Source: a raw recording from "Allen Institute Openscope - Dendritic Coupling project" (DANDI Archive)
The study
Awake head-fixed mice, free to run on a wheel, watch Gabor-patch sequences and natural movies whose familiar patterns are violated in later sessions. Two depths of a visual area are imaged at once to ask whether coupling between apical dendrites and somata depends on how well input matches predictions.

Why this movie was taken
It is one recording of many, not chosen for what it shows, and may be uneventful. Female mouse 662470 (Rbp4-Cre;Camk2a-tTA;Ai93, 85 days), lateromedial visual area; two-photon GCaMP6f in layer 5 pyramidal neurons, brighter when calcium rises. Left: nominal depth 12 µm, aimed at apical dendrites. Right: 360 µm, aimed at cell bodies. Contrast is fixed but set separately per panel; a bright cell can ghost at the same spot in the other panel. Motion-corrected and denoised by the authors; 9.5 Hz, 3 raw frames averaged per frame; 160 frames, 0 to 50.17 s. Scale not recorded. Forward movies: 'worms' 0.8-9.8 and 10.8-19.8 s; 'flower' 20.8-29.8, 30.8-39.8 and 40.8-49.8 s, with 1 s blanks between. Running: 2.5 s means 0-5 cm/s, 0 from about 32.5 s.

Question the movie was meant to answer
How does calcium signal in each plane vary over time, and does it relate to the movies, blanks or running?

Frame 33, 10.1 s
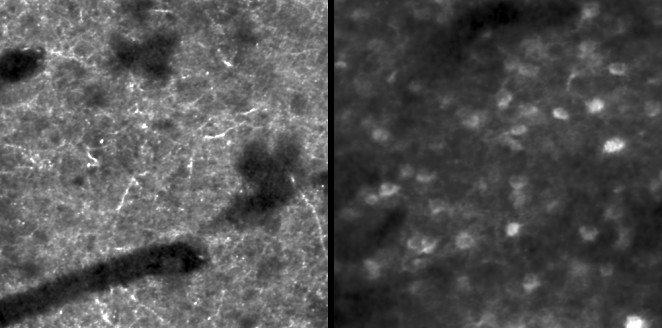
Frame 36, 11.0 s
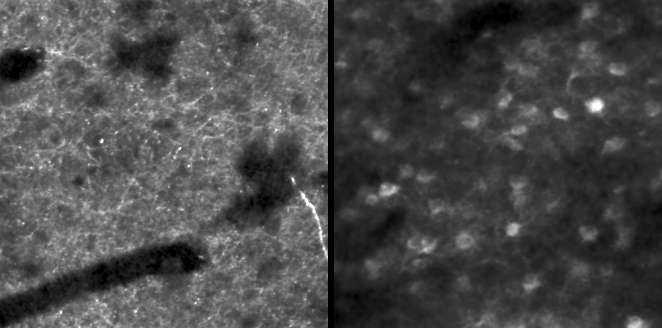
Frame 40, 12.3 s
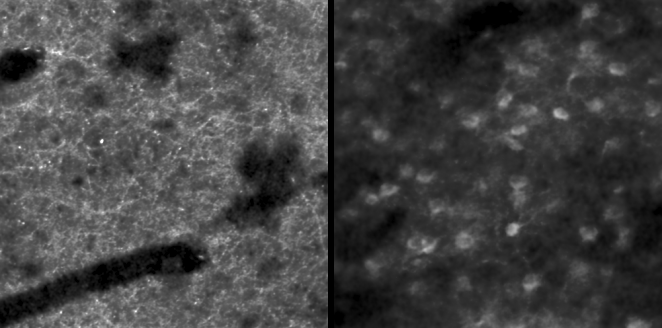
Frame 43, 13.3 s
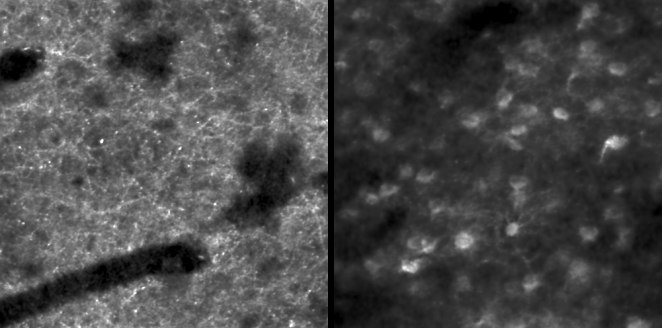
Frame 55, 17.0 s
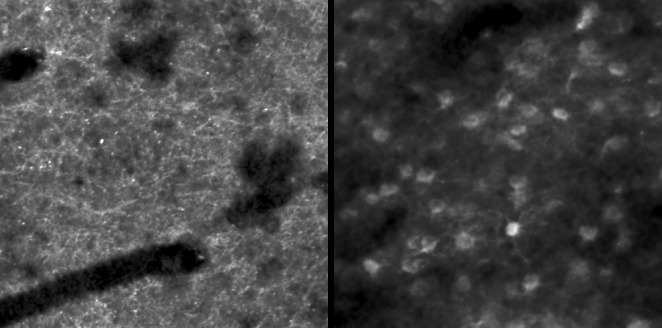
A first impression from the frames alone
One branch set and one soma fire together twice, 22 s apart, and neither is seen alone. Seen: the set lights at 10.1-10.7 s and again at 31.9-32.5 s, each time with the same upper right soma, in different movies and behavioural context. The branches collapse faster than the soma fades. They lie away from the soma's position, so they are not its ghost. Inference: this is probably one neuron sampled at both ends, making it the best cell here for measuring coupling event by event.

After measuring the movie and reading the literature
A cell body and its distant branches, re-identified
A deep nerve cell body and one scattered set of fine branches near the brain surface lit up together in all 4 strong branch events across three recordings of one mouse over 10 days, so they are very probably one neuron, although in 2 of 6 strong cell-body events the branches barely responded.

What cannot be shown comes first: there is no z-stack, so no trunk joins this soma to these branches. That they are one neuron is inferred from activity, in one pair in one mouse.

Layer 5 pyramidal cells send a single apical trunk to the surface, where it spreads into a tuft. The first reader matched a soma to a branch set from two shared events. Both events are real: branches and soma start in the same frames, 33 and 102, and neither is clearly active otherwise in this clip. A branch mask drawn from event 2 alone picks out event 1. Of 71 cells, only this soma shares both onsets. Event 2 is nearly isolated and is the stronger evidence. The branches fade faster, though soma clipping makes the size of that gap approximate.

The main test used two later sessions of the same mouse. Masks transferred by registration find the branches and soma lighting together once in each, 3 and 10 days later, above every displaced mask. The planes shifted differently between days; the ghost followed the soma while the branches followed their own plane, which excludes crosstalk for the branches. Altogether 4 of 4 strong branch events have the soma.

Some measurements go against this. Ten days later a second cell at the field edge correlates with the branches as well as the target does, 0.81 against 0.80. Its place in the main movie shows no rise at event 2, but it lies at the border and may be mostly out of view. Three days later another soma also starts within a frame of the branch event. I therefore put one neuron at about 92%.

The later clip also narrows the claim that neither is seen alone. In 2 of 6 strong soma events the branches barely respond: soma amplitude keeps 75% and 55%, branch signal 14% and 9%. The residue still exceeds nearly all displaced masks, so the branches are weak, not silent. Focus did not change. Denoising may exaggerate the drop. Attenuated back-propagation is a likely cause but was not tested.

This pattern is known. Francioni et al. found 98.6% of dendritic but about 60% of somatic events paired, with small events lost towards the tuft. Six events here agree and cannot give a rate. The record reports no result, and no paper on this dandiset was found.

What remains new is modest: one pair matched without tracing in dense LM tissue and re-found over 10 days. Full, unclipped, non-denoised sessions would be needed to ask whether pattern violation changes its coupling.

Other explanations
Two neurons that co-fire, the tuft's own soma being another or out-of-view cell: about 7%. For: event 1 is in a burst; in rec_15985444 a second cell at the lower edge, (222,324), starts at frame 142 with r = 0.81 and a branch-like fast decay. Against: that cell falls at the bottom edge of the main field, where rows 318-327 show no rise at event 2 (about -0.003) and only 0.03-0.04 at event 1, though most of it may be out of view; event 2 is isolated; the pairing spans 10 days and three clips. The other high spots, (292,64) and (274,127), peak with the branches and could be the target's own processes, seen radiating from it in the correlation map; not shown.
Crosstalk: under 1% for the branches. A ghost exists at the soma, but branches lie about 110-120 px away and move independently of it.
Chance: under 1% (nulls).
Splice, averaging, excerpting or denoiser: could not create branches that reappear at registered positions in separately processed sessions. They can distort: 3-frame averaging limits timing to about 0.3 s, clipping flattens soma peaks, denoising smears about 30 raw frames and may shrink brief weak branch events, and 50 s clips cannot give event rates.

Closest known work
Nearest: PMC6974354 (Francioni et al. 2019; passages opened). Same: awake mouse layer 5 visual cortex, GCaMP; tuft events coincide with the soma (98.6% of dendritic events paired, about 60% of somatic events paired); smaller events attenuate towards the tuft; slower soma kinetics. Differs: V1, GCaMP6s, sparse labelling with single neurons identified, planes 170 um apart. Left as new: one pair matched by activity alone in densely labelled LM, nominal planes 334-348 um apart, and re-found over 10 days.
Beaulieu-Laroche et al. 2019 (not opened, quoted): 83.9% of dendritic and 73.4% of somatic events paired, GCaMP6f.
PMC10860604 (passages opened): same paradigm type, different neurons for the two compartments; calls for simultaneous multiplane imaging.
PMC10192216 (passages opened): day-to-day tracking of regions in separate planes.

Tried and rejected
My own first reading that the branches were silent in the two weak events: withdrawn, because the unselected mask shows a small signal.
General rule that dendrites fade faster: not seen across all events.
Slow branch rise before the soma: probable denoiser smearing, as the median of 120 events shows it. The denoiser's paper was not found, so this rests on its extent only.
Stimulus or running effect: one main event is in a blank and one 1.1 s into 'flower', both at 1-2 cm/s; too few to test.
'Best cell here' for measuring coupling: not tested against other cells; clipping counts against it in these files.

